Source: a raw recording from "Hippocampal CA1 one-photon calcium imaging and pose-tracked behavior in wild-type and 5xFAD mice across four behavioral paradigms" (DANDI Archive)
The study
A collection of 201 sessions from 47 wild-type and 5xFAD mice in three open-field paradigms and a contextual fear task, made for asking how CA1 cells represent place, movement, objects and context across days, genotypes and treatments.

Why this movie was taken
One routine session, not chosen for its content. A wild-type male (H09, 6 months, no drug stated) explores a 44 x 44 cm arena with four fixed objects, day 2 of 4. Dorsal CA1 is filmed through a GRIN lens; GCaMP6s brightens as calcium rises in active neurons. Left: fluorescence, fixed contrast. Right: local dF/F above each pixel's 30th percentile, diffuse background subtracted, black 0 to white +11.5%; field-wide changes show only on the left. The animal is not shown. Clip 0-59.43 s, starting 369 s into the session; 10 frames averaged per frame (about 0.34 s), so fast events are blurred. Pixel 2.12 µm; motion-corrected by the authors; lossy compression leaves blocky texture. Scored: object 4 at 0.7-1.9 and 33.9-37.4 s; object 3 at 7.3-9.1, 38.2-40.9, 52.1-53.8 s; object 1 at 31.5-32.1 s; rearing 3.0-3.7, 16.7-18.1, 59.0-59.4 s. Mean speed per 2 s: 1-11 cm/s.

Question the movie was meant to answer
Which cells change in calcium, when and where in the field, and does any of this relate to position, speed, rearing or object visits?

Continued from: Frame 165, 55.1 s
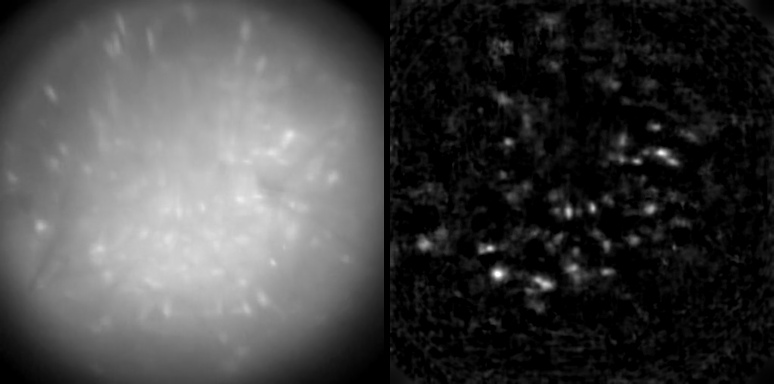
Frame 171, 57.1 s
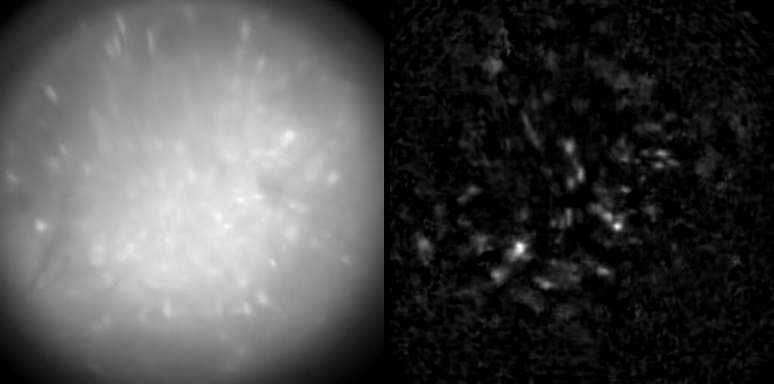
CA1 swaps part of its active set again, recruiting three separate groups within about a second, with no visit or rear scored. Just above centre, one spot rises by 55.4 s and a hooked source beneath it by 55.7 s. Their separate onsets favour neighbouring cells, though the hook could include a neurite. Between the fading lower-left cells, a source is clear by 55.7 s and narrows to a bright, soma-sized core by 56.7 s, suggesting continued spiking in one cell. Below and right of centre, a compact cell surges between 56.1 and 56.4 s, probably with a dense burst, and remains bright to 57.1 s.

The compact lower-left cell and the upper-right source recruited around the last visit fade over one to two seconds, as firing slows and calcium clears.

Raw fluorescence rises broadly as a central spot becomes a thin bar and an oblique streak emerges above it, so focus or vascular change may contribute to those linear signals.

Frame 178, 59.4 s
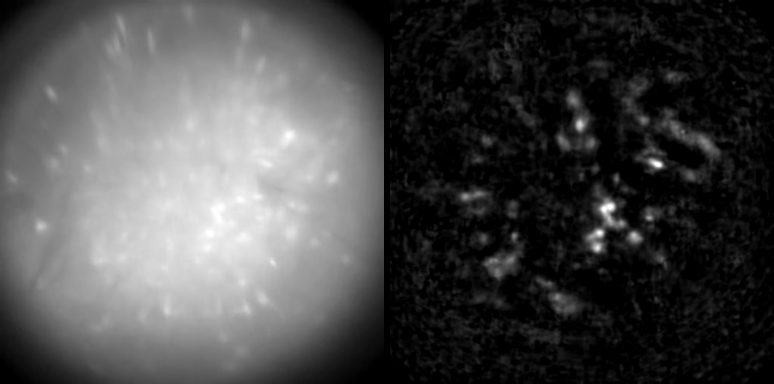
CA1 closes the clip by building a dense active cluster below and right of centre, in steps that begin before the final rear (59.0-59.4 s). Its upper members form a short chain by 58.4 s and brighten through 59.1 s, also in raw fluorescence, suggesting renewed spiking. A lower pair is faint at 58.8 s and strong by 59.1 s, so the rear may coincide with its surge but did not start the cluster.

A compact upper-right cell switches on by 57.4 s and stays bright, suggesting repeated spiking. Above centre, a cell surges only at 59.4 s, during the rear, while the lower-left core and hooked source have faded as calcium clears.

The broad loop around a dark upper-right area sharpens by 59.1 s while raw fluorescence rises modestly; a vessel or optical change may contribute. Across three rears, many cells were recruited in the second, but no resolved source began in all three and onsets stayed staggered. Three rears, the last cut off by the end of the clip, cannot exclude rear-modulated cells.

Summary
CA1 represents experience with sparse, changing sets of active neurons. Spikes admit calcium, and GCaMP6s reports it with a slow decay. In this clip most resolved cells stayed quiet while scattered ones switched on individually and then faded, typically falling to half in two to three seconds, so much of the active set turned over every few seconds.

Some cells stayed bright longer: one above the shadow from about 11 s to 17 s, two central sources from about 28-31 s until about 38 s, one left of the shadow from about 42 s to 51 s, and an upper-right cell from about 46 s to 54 s. The brightest exceeded the display's ceiling, which makes decays look like plateaus. Below that ceiling, the lower central cell declined smoothly after one burst, whereas the upper central source rose again at 33.6 and 40.0 s, the cell left of the shadow at 47 s and the upper-right cell at 50.7 s, implying fresh spiking.

Separated cells joined within about a second at several times, including 11, 17-18, 22.8, 35, 42-43 and 46 s, and a dense cluster closed the clip. A different signal accompanied this turnover: raw fluorescence swung by up to about 20%, by nearly the same fraction from centre to rim.

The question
Partly answered. The movie shows which sources change, when and where: compact transients are scattered across the central field, as at 16.1, 32.9, 44.0 and 59.4 s. The clearest behavioural relation is field-wide. Raw fluorescence followed speed (r = 0.59 across 2-s bins, 0.70 with a one-second delay; at most about 0.3 when speed was shifted in time). Four other mice gave 0.47-0.80 without delay, while this mouse in a larger round arena gave almost none until a delay of about two seconds (0.5). The number of active sources did not rise with speed, and single sources matched speed no more often than chance.

Links to events remain unproven. Many onsets preceded contact or rearing, including the central pair before object 1 and the cluster before the final rear. No source was active in all three object 3 visits or began in all three rears, and overlap between the two object 4 visits was at chance. The second rear had dense recruitment, the others did not. Two or three repeats cannot exclude tuned cells. Position is known only as centre, wall or corner, too coarse to test place fields in one minute.

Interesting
1. Field-wide fluorescence tracks running with a lag of about a second. Locomotion-linked neuropil and out-of-focus activity is plausible; in rats, CA1 speed cells mostly follow speed with a delay [PMC6989659]. Blood flow is an alternative, since activity-independent GFP also brightens at running onset in cortex [PMC12119086], though by only about 1%. Abrupt, even steps of about 4% at 18.5 and 34.9 s suggest some optical contribution. Confidence is high for the correlation and low for its source. A calcium-independent reference channel and frame-by-frame speed would separate these.

2. Some neurons fired again several seconds after switching on, as at 33.6, 40.0 and 47 s. This could reflect slow or repeated passage through a place field, or internally generated firing. I am fairly confident of the renewed spiking, but unsure why. Spike inference at full frame rate, aligned with position across the session, would test this.

3. Neighbouring and distant cells sometimes joined within a second. The densest moments barely exceed what shuffled timing produces, and activity in sources 20-40 µm apart was only marginally more alike than shuffled positions predict. Two-photon work found no clustering of place fields in CA1 [PMC12933062], and one-photon overlap inflates apparent clusters. Confidence in shared input or functional clustering is low. Source extraction and distance-matched correlations over the whole session would test it.

